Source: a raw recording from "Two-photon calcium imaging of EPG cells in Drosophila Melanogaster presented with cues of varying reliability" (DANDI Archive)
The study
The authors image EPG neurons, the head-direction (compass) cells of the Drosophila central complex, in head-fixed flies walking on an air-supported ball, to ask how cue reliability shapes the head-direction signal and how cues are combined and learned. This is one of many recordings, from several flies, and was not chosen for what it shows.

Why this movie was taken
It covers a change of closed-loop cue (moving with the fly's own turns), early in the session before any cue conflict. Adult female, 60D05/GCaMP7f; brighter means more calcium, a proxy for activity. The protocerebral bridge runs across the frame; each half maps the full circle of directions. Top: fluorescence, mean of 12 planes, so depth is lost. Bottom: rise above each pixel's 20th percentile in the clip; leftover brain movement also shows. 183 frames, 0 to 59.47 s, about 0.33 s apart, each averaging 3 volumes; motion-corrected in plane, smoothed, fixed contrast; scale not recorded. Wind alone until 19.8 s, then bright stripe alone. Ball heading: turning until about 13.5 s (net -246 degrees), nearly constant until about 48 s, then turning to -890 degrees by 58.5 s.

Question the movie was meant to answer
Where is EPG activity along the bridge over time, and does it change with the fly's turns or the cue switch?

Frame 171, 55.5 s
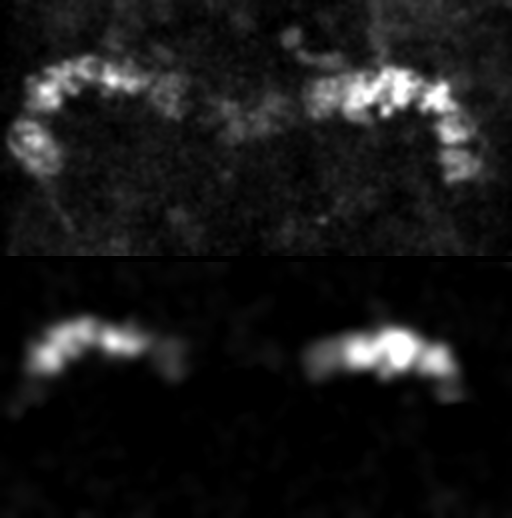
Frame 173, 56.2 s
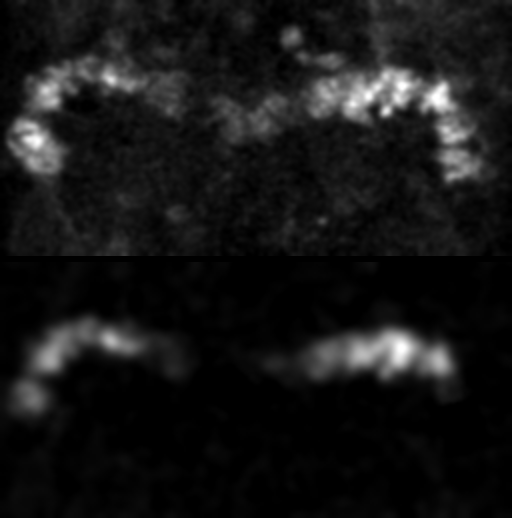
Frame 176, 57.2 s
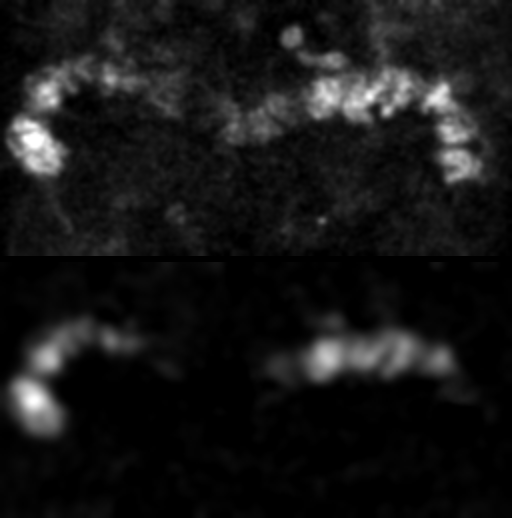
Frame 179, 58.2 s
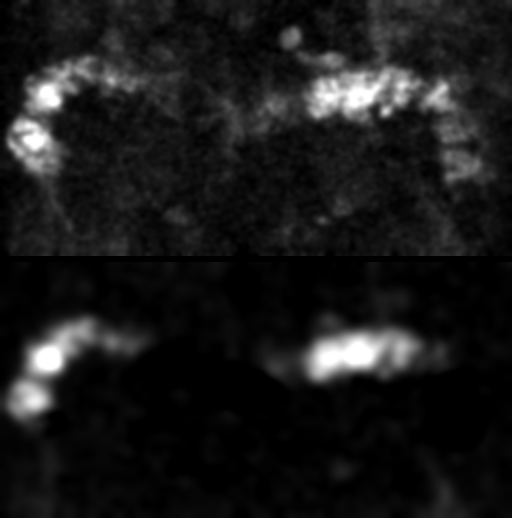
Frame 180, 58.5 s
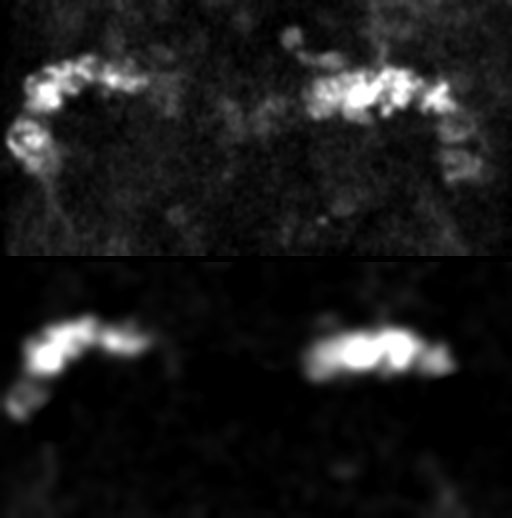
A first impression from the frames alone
The apparently backward hop may be a short-way reset of a lagging bump onto the stripe-defined heading. Frames: from 55.9 s the bump dims and flattens, the left outermost patch returns, the right peak fades and the inner right glomerulus takes over by 57.2 s. The intermediate sites never become the peak in turn. The notes put this at about two and a half glomeruli (roughly 112 degrees) against the ball. Inference from the notes' own values, taking rest before 49.5 s as zero: the bump is near +210 degrees and the ball near +320 at 55.5 s, so the bump lags by about 110 degrees. The ball is near +400 at 57.0 s, so the lag would approach half a circle. After the hop the bump sits near +98, equivalent to +458, while the ball is at roughly +430 to +480 at 57.2 to 57.5 s. A hop against the turn would thus land close to the correct heading. A landmark input could do this by growing a new bump at the cue-specified site while the old one fades, taking the shorter way round once the lag is near 180 degrees. This would explain the flattening, the hop and the renewed agreement together. The ball values are coarse and unity cue gain is assumed.

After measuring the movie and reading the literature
Fly compass skips part of a fast spin
In one event, while a tethered fly spun almost a full turn with a stripe as its landmark, its compass bump dimmed and appeared to move back for two seconds before returning to where it had been; nothing shows that this corrected an error, and a faint, blurred sweep the right way round may be what happened.

EPG compass cells carry one bump of activity per bridge half, which should circle as the fly turns. Late in this clip, under a bright stripe in closed loop, the bump dims, moves back, then moves forward again. The question is whether that is a lagging compass being reset onto the stripe.

What could decide it, ball and stripe data at full rate, cannot be run here. The nearest test came out against the idea. If the hop corrected a lag, the offset between bump and ball afterwards should equal that before the turn. At recorded ball samples it was about 150 degrees before (from an almost invisible bump), 14, 25 and -11 just before the hop, and -4 after it. The match at 57.2-57.5 s follows if the ball turned 330 degrees and the bump did not: the offset then crosses every reference once.

What is seen is one event in one fly. The bump goes from 184 to 123 degrees in about two seconds, in both halves, without brain movement. The size is 60 to 110 degrees depending on weighting, so it is less of a hop than described. On the right an intermediate site dips as in fade-and-grow and not as in a smooth slide; on the left it does not.

Several measurements weaken my own account too. The offset I call the earlier alignment rests on 67 degrees of turning, and it shifted by about 140 degrees during the previous turn. The backward move starts before the fastest part of the spin. A dimmed or very fast onward sweep, which I first set aside, fits the small rises measured in the sites it would cross. In fly 53, a spin of 278 degrees in 1.5 s also brought no clear circuit and a return to the same offset, but there the opposite sites lit up midway, which looks like a blurred sweep. Backward windows also occur in 2 of 5 other movies on a finer scan, though not as clear copies.

So the likely account is ordinary: tracking lost or blurred in a fast near-full spin, seen in 2 of 2 such spins, with slip and blurred sweep not separable. A landmark short cut remains possible and untested. The nearest opened work is a fall in network gain during reorientation in mice (PMC10060160) and the suggestion that a weak bump destabilises the fly compass (PMC5440168). The passages searched in the source paper do not describe the event. Volumes at 9.18 per second and 50 Hz ball tracking exist and would settle it.

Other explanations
1. First reader's reset onto the pre-turn reference: about 5%. For: numbers coincide at 57.2-57.5 s. Against: offset -4, not about 150, at 58.5 s; pre-turn bump almost invisible; the crossing is forced.

2. Landmark-driven short cut relative to the 52.5-55.5 s offset (old bump fades, new one grows): about 15%. For: dimming; right site 12 dips, which a smooth slide does not give (0 of 9) and fade-and-grow does (2 of 2). Against: no dip on the left; starts at a lag of about 20-40 deg (interpolated), not near 180; stripe not seen; mixtures also fit smooth passes.

3. Dim or fast onward sweep with the turn: about 30%, raised from 12%. For: ordered rises (site 15 at frame 171, 16 and 9 at 175, left 1 at 177, 2 at 178); sizes within what a dimmed sweep gives; fly 53 shows the opposite sites lighting mid-spin. Against: gap sites never exceed still level; sites 1, 2, 10, 11 begin rising at 171-172, too early; release from inhibition would look similar.

4. Real counter-turn of the ball between 1.5 s samples: about 12%. Cannot be excluded; would need about 300 deg of return within 1 s.

5. Motion, focus or display artefact: about 3%. Frame averaging is treated under 3.

A stripe out of sight behind the fly could cause the loss; not testable.

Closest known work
Nearest opened: PMC10060160, mouse thalamic head-direction cells. Same: reorientation comes with a transient fall in network gain. Different: imposed cue shifts, mouse; here no cue shift, and the offset ends where it began.

PMC5440168 (opened): fly E-PG bump with slow offset shifts in tracking; cites cue jumps resetting the bump; suggests low bump amplitude destabilises the compass. Different: no single slip of this kind in the passages read.

PMC9729112 (opened): excludes cue positions 150-210 deg behind the fly as unseen; a possible cause only.

PMC11365315 (opened): model, averaging at small conflict and winner-take-all at large; simulation.

PMC12321575 (opened): source study. PMC4704792 (Seelig and Jayaraman 2015) not available. Kim et al. 2017 recalled, not read.

Left as new: one event in which a dimmed bump moves back during a near-full spin under a single stripe, with no demonstrated cause.

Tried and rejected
Node-to-node scan of other movies (0 hits): too coarse; a sliding-window scan found hits in 2 of 5 movies, so 'absent elsewhere' is withdrawn. Exclusion of any onward sweep: withdrawn after simulation with dimming. Mixture versus single-profile fits: not diagnostic. Nine baseline and weighting choices: direction and 52.5-58.5 s offsets robust, hop size not, pre-turn offset loose. Motion: <=0.25 px. Saturation: under 1% of pixels; top panel used, gamma undone.

Could processing have produced it? Three-volume averaging (0.33 s) and calcium decay cannot by themselves make a two-second backward drift in both halves, but together with the 1.5 s ball values they can hide a fast onward sweep and leave a decaying old bump beside a new one. Plane averaging mixes depths but affects both halves alike only by chance. The display baseline was not used.

